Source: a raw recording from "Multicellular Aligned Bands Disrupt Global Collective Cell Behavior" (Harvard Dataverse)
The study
The authors confine primary pig aortic valve interstitial cells to small circular collagen islands, microcontact-printed on soft (~20 kPa) polyacrylamide gels, and study how the cells behave as a group. Cell type is inferred from the paper; the files are unlabelled.

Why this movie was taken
It is one of several untreated islands imaged about daily, alongside separate time-lapse and calcium-depletion experiments. Standard medium (DMEM, 10% FBS), changed every 48 h. Grey is 10x phase contrast; there is no fluorescent marker, and a caspase dye added before imaging is not shown. The island is nominally 400 µm across; about 1 µm per pixel (inferred). Four frames, culture days 1 to 4: 0, 27.4, 50.8 and 80.1 h, with day 1 about 24 h after seeding. Single cells cannot be followed between frames. The island was relocated and cropped each day, so focus, optical contrast and position vary. Background was evened out, then one fixed contrast applied.

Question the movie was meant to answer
How, if at all, do the arrangement of the cells and their coverage of the island change over days in culture?

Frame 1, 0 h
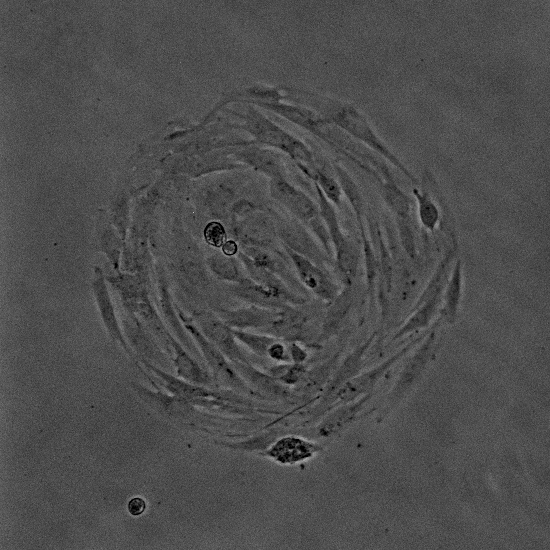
Aortic valve interstitial cells are the fibroblast-like cells that maintain the valve's collagen matrix. They pull on that matrix through actomyosin and integrin adhesions, and on each other through cell-cell junctions. Here they can adhere only to a collagen disc on soft gel, so the disc's edge acts as a boundary for the whole group. In other confined spindle-cell layers, cells at such an edge tend to turn parallel to it and pass that alignment inward by crowding and contact, while tension builds across the sheet. The experiment asks whether this order and the cells' hold on the island last over days.

About a day after seeding, the cells have already spread into a nearly continuous, roughly circular sheet. Long spindle cells wrap around the rim, most clearly along the right and lower sides, so the boundary is probably already guiding them. Toward the middle, cells are broader and flatter, and many lie obliquely, so circumferential order is weaker there. A few rounded bodies sit on the sheet and a dark, granular cell bulges at the lower rim; these could be dying, dividing or poorly attached cells, which phase contrast alone cannot settle. The bare gel outside holds almost no cells, so the confinement is working.

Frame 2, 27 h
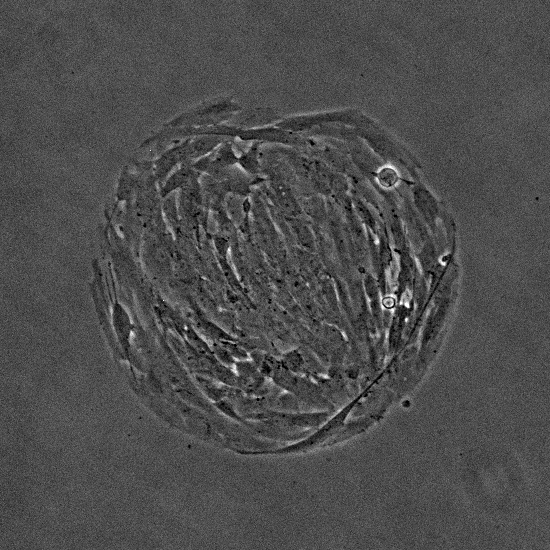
The sheet still holds nearly the whole island a day later, but its cells now look narrower and more tightly packed, and their order has changed. Cells through the middle run roughly parallel along one steep oblique axis, while rim cells still follow the boundary. In other confined spindle-cell layers, crowding aligns neighbours, and a straight core inside a curved rim leaves mismatch zones at the ends of the core axis. The disordered, angular cells near the top and lower interior fit that pattern. Division probably adds to the crowding, though no count was made.

Bright seams between cells on the right and lower left could be small gaps or thickened, contracting edges; contrast and focus also differ between days. A long, taut cell cuts across the lower-right rim like a chord, suggesting tension. A rounded cell tethered by thin processes at the upper right may be dividing or detaching. The earlier rounded pair and granular rim cell are no longer recognizable, their fate unknown.

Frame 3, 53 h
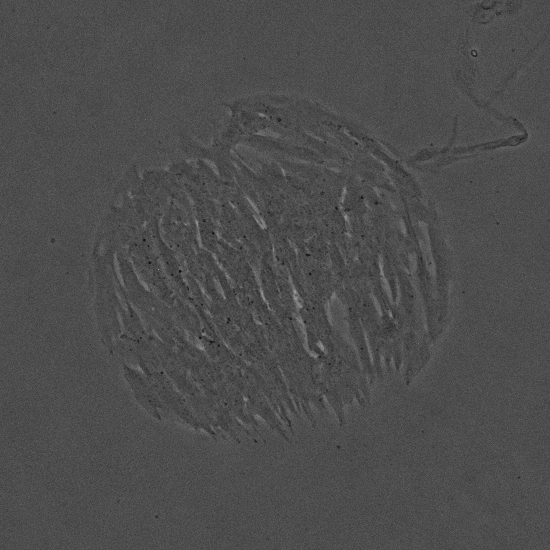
By day 3 the valve cells have extended their common oblique alignment through most of the island, and the rim has given up its circumferential order at both ends of that axis. Along the lower and lower-right edge, wrapping cells are no longer seen; cell ends now meet the boundary as a row of points, and the margin cuts inside its former outline. The opposite, upper-left margin has also pulled back, by roughly 30-40 µm, and is notched, with cells meeting it end-on. These are the two regions where disordered cells sat between core and rim a day earlier. Curved cells persist on the flanks and at the top. The taut chord-like cell is gone, so the rim probably detached or was pulled inward at the axis ends. Reorientation alone could contribute: confined embryonic fibroblasts can turn from circumferential to radial at a disc's edge by 48 h, which needs contractility and cell-cell adhesion (PMC8478414). Here only two opposite arcs turn end-on.

Actomyosin tension in a coaligned sheet probably sums along the cells' axis and loads adhesions at their ends. Elongated pale slits between cells, one broad, suggest small gaps opening, but contrast is weaker today. Spindle-shaped material now extends from the upper-right rim over bare gel, either escaping cells or a peeled strand, so confinement may be failing locally. Most of the island remains covered.

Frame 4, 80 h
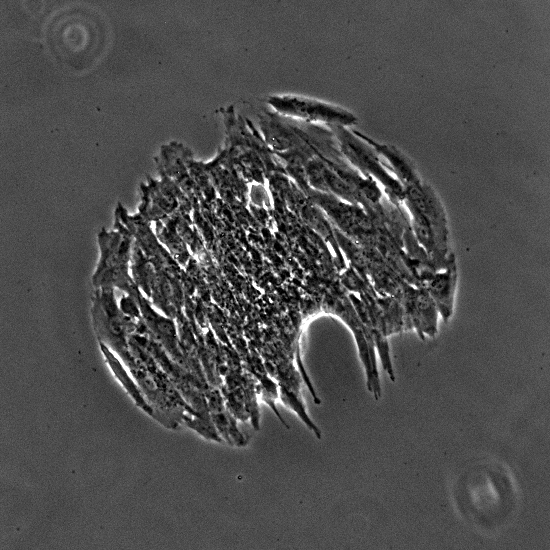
The valve cells are losing their hold on the island, most of all at the lower-right end of their common axis. A bay about 60 µm wide now opens through the lower edge and reaches roughly 120 µm inside the original outline. Its inner end lies near the broad slit seen on day 3, so that gap may have widened until it broke through. Its smooth concave edge hangs between taut, narrow cells whose tips still reach close to the day-3 margin, some 15-45 µm short of the original outline. This is the shape expected when actomyosin tension pulls a free edge inward between surviving adhesions. Confined embryonic fibroblast sheets on soft substrates also retract into aggregates, a tendency tied to contractility and cell-cell adhesion (PMC8478414). Collagen peeling or cell death could contribute here.

The lower-right margin beside the bay has retreated further, and the upper-left margin, already drawn in on day 3, is scalloped between pointed anchors. A bright-edged opening about 20 µm across in the upper interior may be a hole, though its floor looks less uniform than the bare gel in the bay. Oblique alignment persists, while curved cells still line the upper right and lower left. The granular core suggests crowding or piling up, but contrast is much stronger today. The strand outside is gone, which weakens the idea that confinement was failing there.

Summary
Valve interstitial cells pull on their collagen island through actomyosin and integrin adhesions, and on one another through junctions, so order and attachment are probably linked. At 0 h, about a day after seeding, spindle cells wrapped the rim around broader, less ordered central cells, and the sheet covered nearly the whole island. By 27 h the sheet looked more crowded; its core ran along one steep oblique axis while rim cells still followed the boundary, leaving a mismatch zone at each end of the axis. By 51 h that axis crossed most of the island. At its lower-right and upper-left ends, pointed cell ends replaced wrapping cells and the margin had retreated, and pale slits suggested small gaps. By 80 h a deep, smooth bay opened through the lower edge between taut cells, the upper-left rim was scalloped, and the interior held a possible small hole. Tension summed along coaligned cells, overloading adhesions at their ends, probably drove this loss. Collagen peeling, gel damage or cell death could also contribute; force and death were not shown.

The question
Both arrangement and coverage change. Mixed order with a circumferential rim (0 h) becomes an oblique core inside a curved rim (27 h), then oblique alignment through most of the island (51 and 80 h), with curved cells surviving on the flanks. Coverage is nearly complete at 0 and 27 h, roughly nine tenths at 51 h and about 85% at 80 h; these values shift by several percent with image contrast. Sister islands show that the outcome varies. Island 24-1 is split by clefts along its cells by 51 h; island 29-1 has holes and a torn rim by 51 h and is a compact aggregate at 80 h; island 2-2 stays covered at all four visits. The movie answers clearly for this island, but only partly for the system: there are four time points, variable contrast and no force, death or collagen signal. It cannot show that alignment causes detachment.

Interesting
1. Edge loss is directional. From 51 h the margin fails mainly at the lower-right and upper-left ends of the cell axis, close to the two mismatch zones (half-integer alignment defects) present at 27 h, while flanks parallel to the axis hold. End-loaded adhesions or stress concentrated at defects could explain this; moderate confidence. In epithelial sheets on soft gels, alignment defects have been linked to hole formation (PMC13469578). Test with traction and monolayer stress maps across many islands, with and without myosin inhibition.

2. The bay may have begun inside the sheet. Its inner end at 80 h lies near the broad slit at 51 h, suggesting a junctional or adhesive gap that tore outward; but that margin was already retreating at 51 h, so it could equally have been drawn inward from the edge. Confidence is low, because the 29-hour interval hides the break. Test with frequent imaging of labelled membranes and collagen.

3. Surviving rim cells may be separating from the sheet. At 80 h, thick, bright-edged spindles lie tangent to the upper-right and lower-left rim, partly set off by gaps. They could be contractile, myofibroblast-like cells or simply rounding up; low confidence. Test with α-smooth muscle actin, phosphorylated myosin, cadherin and caspase staining.

